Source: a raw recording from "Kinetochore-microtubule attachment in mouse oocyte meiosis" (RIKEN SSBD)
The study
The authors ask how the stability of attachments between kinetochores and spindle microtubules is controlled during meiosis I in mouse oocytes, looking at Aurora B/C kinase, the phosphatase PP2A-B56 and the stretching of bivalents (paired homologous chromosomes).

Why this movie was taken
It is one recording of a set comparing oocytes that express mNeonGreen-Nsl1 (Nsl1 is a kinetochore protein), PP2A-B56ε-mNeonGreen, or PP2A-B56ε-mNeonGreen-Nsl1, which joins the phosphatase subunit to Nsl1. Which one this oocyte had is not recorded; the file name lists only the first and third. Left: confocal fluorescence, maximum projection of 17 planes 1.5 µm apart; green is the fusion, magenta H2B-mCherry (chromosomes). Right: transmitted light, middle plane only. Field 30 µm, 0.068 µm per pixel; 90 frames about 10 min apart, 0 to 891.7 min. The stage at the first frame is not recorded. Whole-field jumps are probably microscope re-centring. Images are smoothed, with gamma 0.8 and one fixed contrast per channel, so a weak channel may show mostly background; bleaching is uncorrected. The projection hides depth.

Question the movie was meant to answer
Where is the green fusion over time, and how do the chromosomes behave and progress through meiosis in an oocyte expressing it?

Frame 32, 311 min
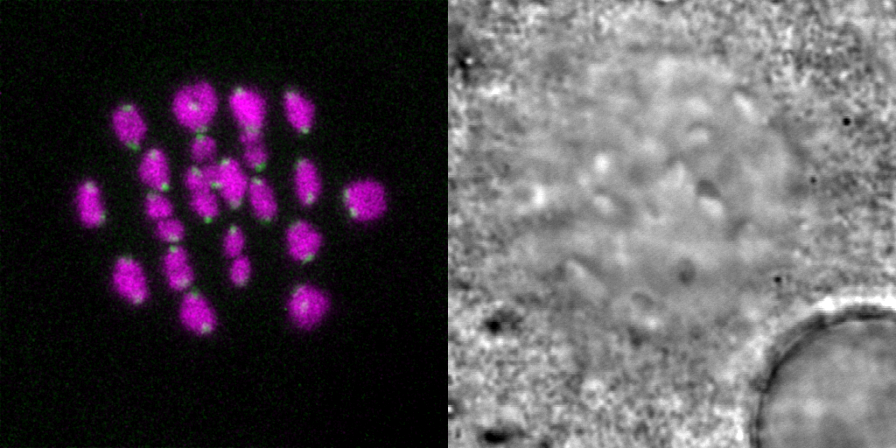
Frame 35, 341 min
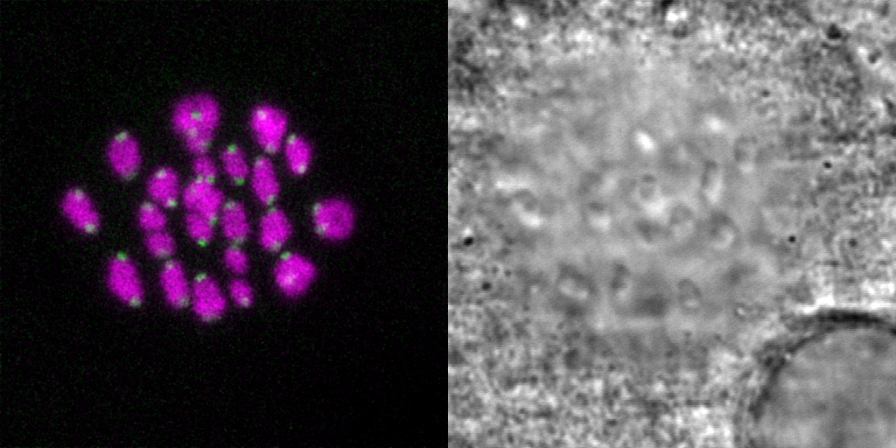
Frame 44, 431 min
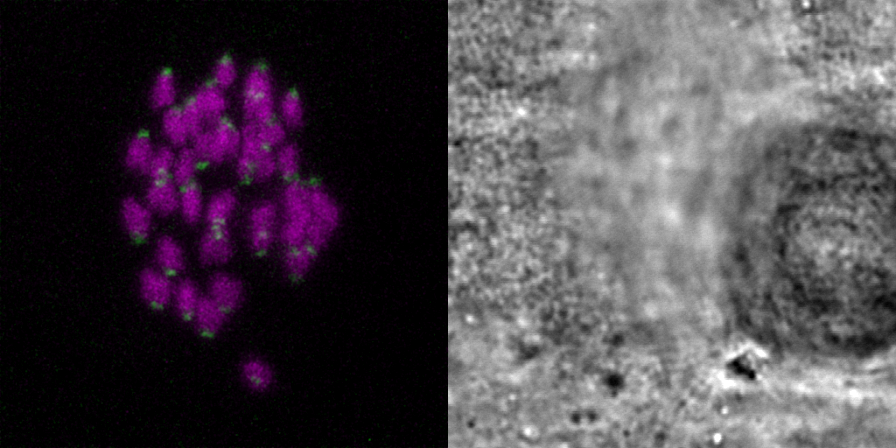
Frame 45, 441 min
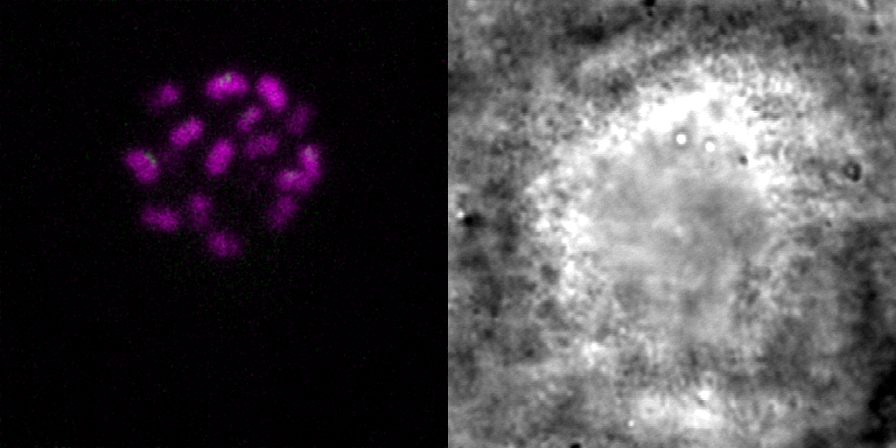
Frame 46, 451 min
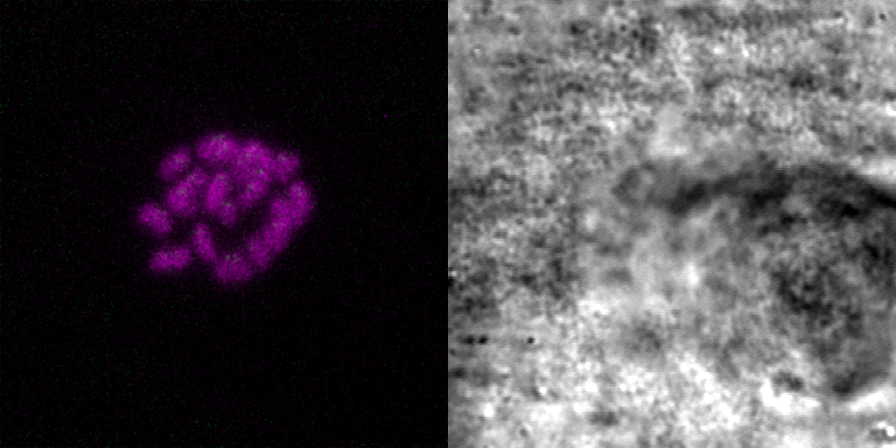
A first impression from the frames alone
Homologues start to separate from a deep, unaligned band of bivalents. Seen: at 401-411 min (frames 41-42) bivalents still lie several deep, spread about 12-13 µm along the spindle axis. At 431 min there are clearly more than 20 bodies. Kinetochores tend to lead toward opposite sides in the upper and lower parts, and the two sets intermingle. Established: unaligned bivalents do not necessarily block anaphase I in mouse oocytes. Here, though, nearly the whole group lacks a plate, not one or two bivalents. Inference: the checkpoint may have been silenced because kinetochores were attached, whatever their position. That is what early attachment stabilisation could produce, but the fusion is unknown and control Nsl1 expression might do the same. A plate does form in meiosis II, so general failure of congression is a weaker explanation.

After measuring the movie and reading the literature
Scattered chromosomes are probably a plate seen face-on
In this one egg cell, chromosome pairs that look scattered just before the first division are probably an ordinary flat plate seen nearly face-on, because the flattened picture hides depth; this could not be proved without the original image stack.

The test that would settle this, the depth of each bivalent, cannot be run, because only a maximum projection is supplied. That projection could itself have produced the finding. One oocyte and one division were judged.

In mouse oocytes, paired homologues normally gather on a plate across the spindle before they part. The first reader saw a band about 12 µm deep at 401-411 min and inferred anaphase without a plate. The projected layout is real: 12.4-12.7 µm along the mean bivalent direction and 14.2-15.3 µm across it, followed by a rise to 30 segmented bodies at frame 44. What is unsupported is treating the vertical image direction as the full spindle axis.

Several features favour a plate seen nearly face-on. Earlier, at frames 16-28, bivalents form a wide ring with a few inside, as a prometaphase belt would look from the spindle's end. Homologous kinetochores then lie only 1.8-2.1 µm apart in projection, against 3.6 µm for five bivalents in another oocyte. With 20 hand-placed centres, neighbours are 2.65 µm apart on average; no run of any deep model reached this, and only layers 1-2 µm thick came close. In the single transmitted-light plane, 23 of 25 segments at frame 42 are brighter than their surroundings, against about half after shifting. Soon after separation, one set appears as a rosette.

Other measurements are less helpful. Automated centres do not separate deep from flat models, and spacing is at least as wide before any plate exists. The transmitted-light score missed a face-on plate visible by eye in another movie, and was also positive in 13 of 19 segments in prometaphase. Bivalent directions are only moderately parallel, body lengths overlap those of other movies, and one common separation vector fits weakly. The spindle also turns or shifts before the rosette. I therefore put the face-on plate at about 0.85, a truly deep group at 0.07, and a plate with several off-plate bivalents at 0.08.

None of three other movies shows a whole unaligned group separating; one shows a similar face-on layer followed by rosettes. The nearest opened paper, PMC3816256, describes belt, perpendicular spindle elongation and plate, so nothing is left as new. PMC7072534 reports the proposal that attachment, biorientation and APC/C activation are independent, but that is not needed here. Cause and checkpoint state are untested, and the fusion is unrecorded. The source paper was not openly available.

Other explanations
1) Deep unaligned group with the spindle axis in the image plane: about 0.07. For: projected extent along the bivalents; automated spacing does not exclude it. Against: hand-centred spacing, short kinetochore spacing, belt and rosette.
2) Mixed: a tilted plate plus several genuinely off-plate bivalents, enough to make it imperfect: about 0.08. One small body lies apart at the bottom of frame 44. Depth is needed.
3) Poorly stretched bivalents instead of foreshortened ones: compatible with short spacing and similar body lengths, and can coexist with 1 or 2; alone it does not explain the rosette.
4) Checkpoint silencing by the phosphatase fusion: a mechanism, untested; fusion, checkpoint markers and attachments are unrecorded.

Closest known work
Nearest opened: PMC3816256 (passages): describes the prometaphase belt, spindle elongation perpendicular to it, and bi-orientation on a metaphase plate. Same: this sequence viewed down the axis would give the picture here. Differs: viewing direction is not its subject. Nothing is left as new.
PMC7072534 (passages opened): reports the proposal that microtubule stabilisation, biorientation and APC/C activation are independent and timed; cites Lane 2012 on attachment rather than alignment. Differs: no whole-group unaligned anaphase is established here.
PMC12457643 (passages opened): misaligned chromosomes in Kif11-reduced oocytes with delayed or blocked anaphase; mutant, so different.
PMC3898714 (abstract opening only): the first division is unaffected by rare misaligned bivalents; rare, not the whole group.

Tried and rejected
Automated spacing and rendered-image models: did not separate deep from flat arrangements. Transmitted-light correlation as a depth test: positive here, but it missed a face-on plate visible by eye in other2 frame 34 and was positive in prometaphase, so support only. One shared separation vector at anaphase: weak autocorrelation peak at 7.4 µm, 0.085, and weak two-copy fit. The first fit script crashed, so its rotation/scale match to the later rosette gave no result. Automated kinetochore pairing in other4: n=1 or none.

